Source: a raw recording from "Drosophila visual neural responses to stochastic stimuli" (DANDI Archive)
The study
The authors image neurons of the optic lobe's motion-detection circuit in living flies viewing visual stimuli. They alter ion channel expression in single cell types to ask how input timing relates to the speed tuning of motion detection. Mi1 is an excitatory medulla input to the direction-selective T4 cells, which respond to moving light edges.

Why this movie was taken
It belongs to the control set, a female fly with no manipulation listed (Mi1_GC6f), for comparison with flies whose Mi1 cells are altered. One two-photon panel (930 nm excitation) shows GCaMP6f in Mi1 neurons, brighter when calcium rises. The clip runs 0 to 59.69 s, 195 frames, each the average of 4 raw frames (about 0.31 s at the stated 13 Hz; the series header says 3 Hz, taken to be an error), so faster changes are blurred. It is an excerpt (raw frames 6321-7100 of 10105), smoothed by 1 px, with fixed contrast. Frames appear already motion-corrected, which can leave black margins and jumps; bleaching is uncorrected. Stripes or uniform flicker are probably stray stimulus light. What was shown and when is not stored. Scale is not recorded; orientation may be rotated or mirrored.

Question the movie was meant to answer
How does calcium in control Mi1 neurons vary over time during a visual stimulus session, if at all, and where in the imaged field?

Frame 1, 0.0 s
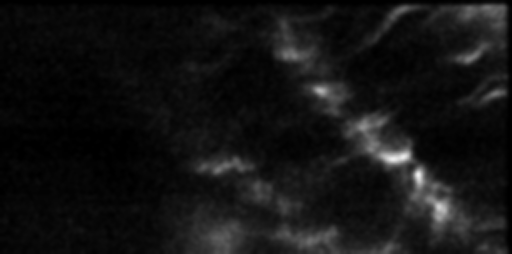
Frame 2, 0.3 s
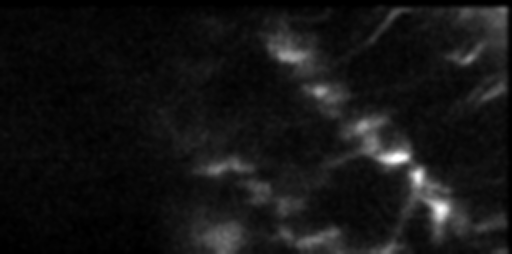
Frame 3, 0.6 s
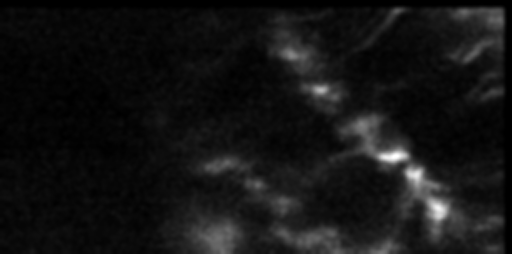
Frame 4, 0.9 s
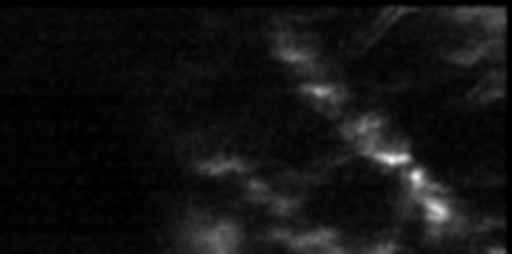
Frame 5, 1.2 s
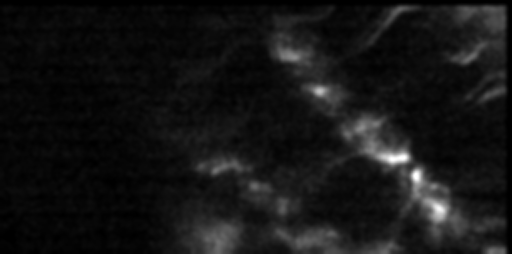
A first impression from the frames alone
One Mi1 column gives discrete, repeated calcium transients while its neighbours do not. Seen: the kymograph across this arbor shows nearly thirty brief peaks of one or two frames, irregularly spaced, with quiet gaps. Some peaks fall in unusually sharp frames (1.5, 18.5, 52.6 s), so focus may add to those. But the arbor stays dim in other sharp frames (11.7, 27.1, 32.3 s), and it is bright at 6.8 and 39.1 s when the brighter-end arbors are not at their sharpest. Known: Mi1 cells are graded columnar neurons expected to follow local light. Inference: either only this column's receptive field saw changing light (for example, neighbours look off the screen or at an unchanging part of it), or this cell produces events of its own. The background predicts neither event-like activity nor restriction to one column.

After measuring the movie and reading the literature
One Mi1 column flashes, mostly without its neighbours
In one minute from a control fly, one Mi1 visual neuron column brightened 28 times while the five arbors beside it stayed almost flat; the cause is untested, and similar lively columns are common in other recordings.

The tests that would settle cause cannot be run: there is no stimulus file, darkness recording, receptive-field map or eye tracking, and the unaveraged frames are not available. What follows concerns one arbor in one fly over one minute.

Mi1 neurons carry local light signals through the columns of the fly medulla. The first reader's observation holds. The arbor brightens 28 times, while the other five in its row have 5, 1, 0, 5 and 1 peaks by the same rule. Regressing image shift, sharpness and shared fluctuations leaves 26 of its 29 high-passed peaks. A dim patch in the deeper layer, placed where the same column should have its second arbor, rises at 27 of 28 events (r = 0.80). Restriction is about tenfold, not complete: the nearest neighbour rises slightly at the same times. Three brighter arbors contain clipped pixels, but their unclipped pixels show no comparable events.

Some results count against too strong a reading. Events fall in slightly sharper frames, and neighbouring arbors also have distant correlated patches, probably from motion. The case for calcium therefore rests on regression, position and event-by-event agreement together.

Stray light reveals a 10 s display cycle in all six movies, probably flicker alternating with a steady screen. The arbor shows no preference: 15 events in flicker and 13 in steady blocks, with no excess power at the cycle. The same power test marks 20 of 25 places in other movies, but none of the other regions tested here. Yet it would often miss a small step, and event splits are near even in 23 of those 25 places. Only strong locking to the blocks is excluded.

Nor is the behaviour rare. Event-rich columns are common in four of five other movies, and 5 of 25 sampled places lack cycle power, one of them in the same fly. The distinctive part is the nearly flat row beside this arbor.

Averaging four frames blurs events and can hide fast stimulus-following. One optical plane may miss cells. The excerpt is 780 of 10105 raw frames. None of these readily creates flashes in one column, but they could make ordinary visual responses look like isolated events.

The first reader's two causes both remain. Local light, from the display or from retinal movement across an edge, is the simpler. Retinal saccades are known to activate other fly visual neurons (the nearest paper opened). Intrinsic events are possible but unisolated. The source paper could not be opened. Interest is modest.

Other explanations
1. Local light outside display control: about 0.40. For: retinal saccades activate other fly visual neurons. Against: no eye or leg record.

2. Display pattern present in both blocks, or fast flicker responses that look equal after averaging: about 0.35. For: event-rich columns elsewhere are usually cycle-locked yet have near-even event splits, so A1 may differ little from them. Against: no 0.1 Hz power in A1.

3. Cell-intrinsic or spontaneous input: about 0.16. For: events in both blocks, little sharing with neighbours. Against: not isolated by any test; no darkness data.

4. Motion, focus, splice or projection artefact: about 0.04. For: small focus and shift offsets at events, and motion-linked remote correlations in neighbours. Against: regression, the deep patch at 27 of 28 events, no repeated frames.

5. Remainder, including calcium from an overlapping cell: about 0.05. Quiet neighbours (unhealthy, at a calcium ceiling or off the screen) would be compatible with 1-3.

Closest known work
Nearest: PMC10103069 (opened as passages). Spontaneous retinal saccades before a stationary scene activate lobula-plate neurons. Same: visual-neuron activity without a changing display. Differs: HS/VS electrophysiology with retinal tracking; no Mi1 in the retrieved passages.

PMC13211874 (passages): GCaMP6f in Mi1, ON responses to flashes and local receptive fields. Same cell and indicator; differs in being stimulus-aligned averages.

PMC8891015 (passages): Mi1 voltage follows luminance under white noise.

PMC8371135 (passages): OFF-pathway calcium imaging, not this.

PMC9474608 (source): could not be opened.

Left as new: only an example, one Mi1 arbor with 28 events in 60 s beside five nearly flat arbors, without detectable 10 s locking.

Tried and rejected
Motion or focus as the whole cause: rejected, although events fall in slightly sharper frames.

Equal events hidden in brighter neighbours: rejected, including for clipped arbors.

Remote correlation as sole proof of one cell: rejected as unspecific.

Stray light as the source of cycle locking in other movies: the locking persists after row-matched background subtraction (20 of 25).

Event split as proof of stimulus independence: rejected as weak. My earlier statement that an unlocked event-rich column did not recur was wrong; 5 of 25 seeds qualify.

A1 against full-frame leak in flicker blocks: largest |r| 0.21, similar in neighbours. Row-band leak: r up to 0.24 at zero lag, sign changing with row. Neither was taken as a visual response; a weak one is not excluded. The leak itself did not repeat between blocks, so A1's lack of repetition (mean r about 0) is uninformative.

Circular-shift p values of checks are unreliable for a periodic signal and are not used.

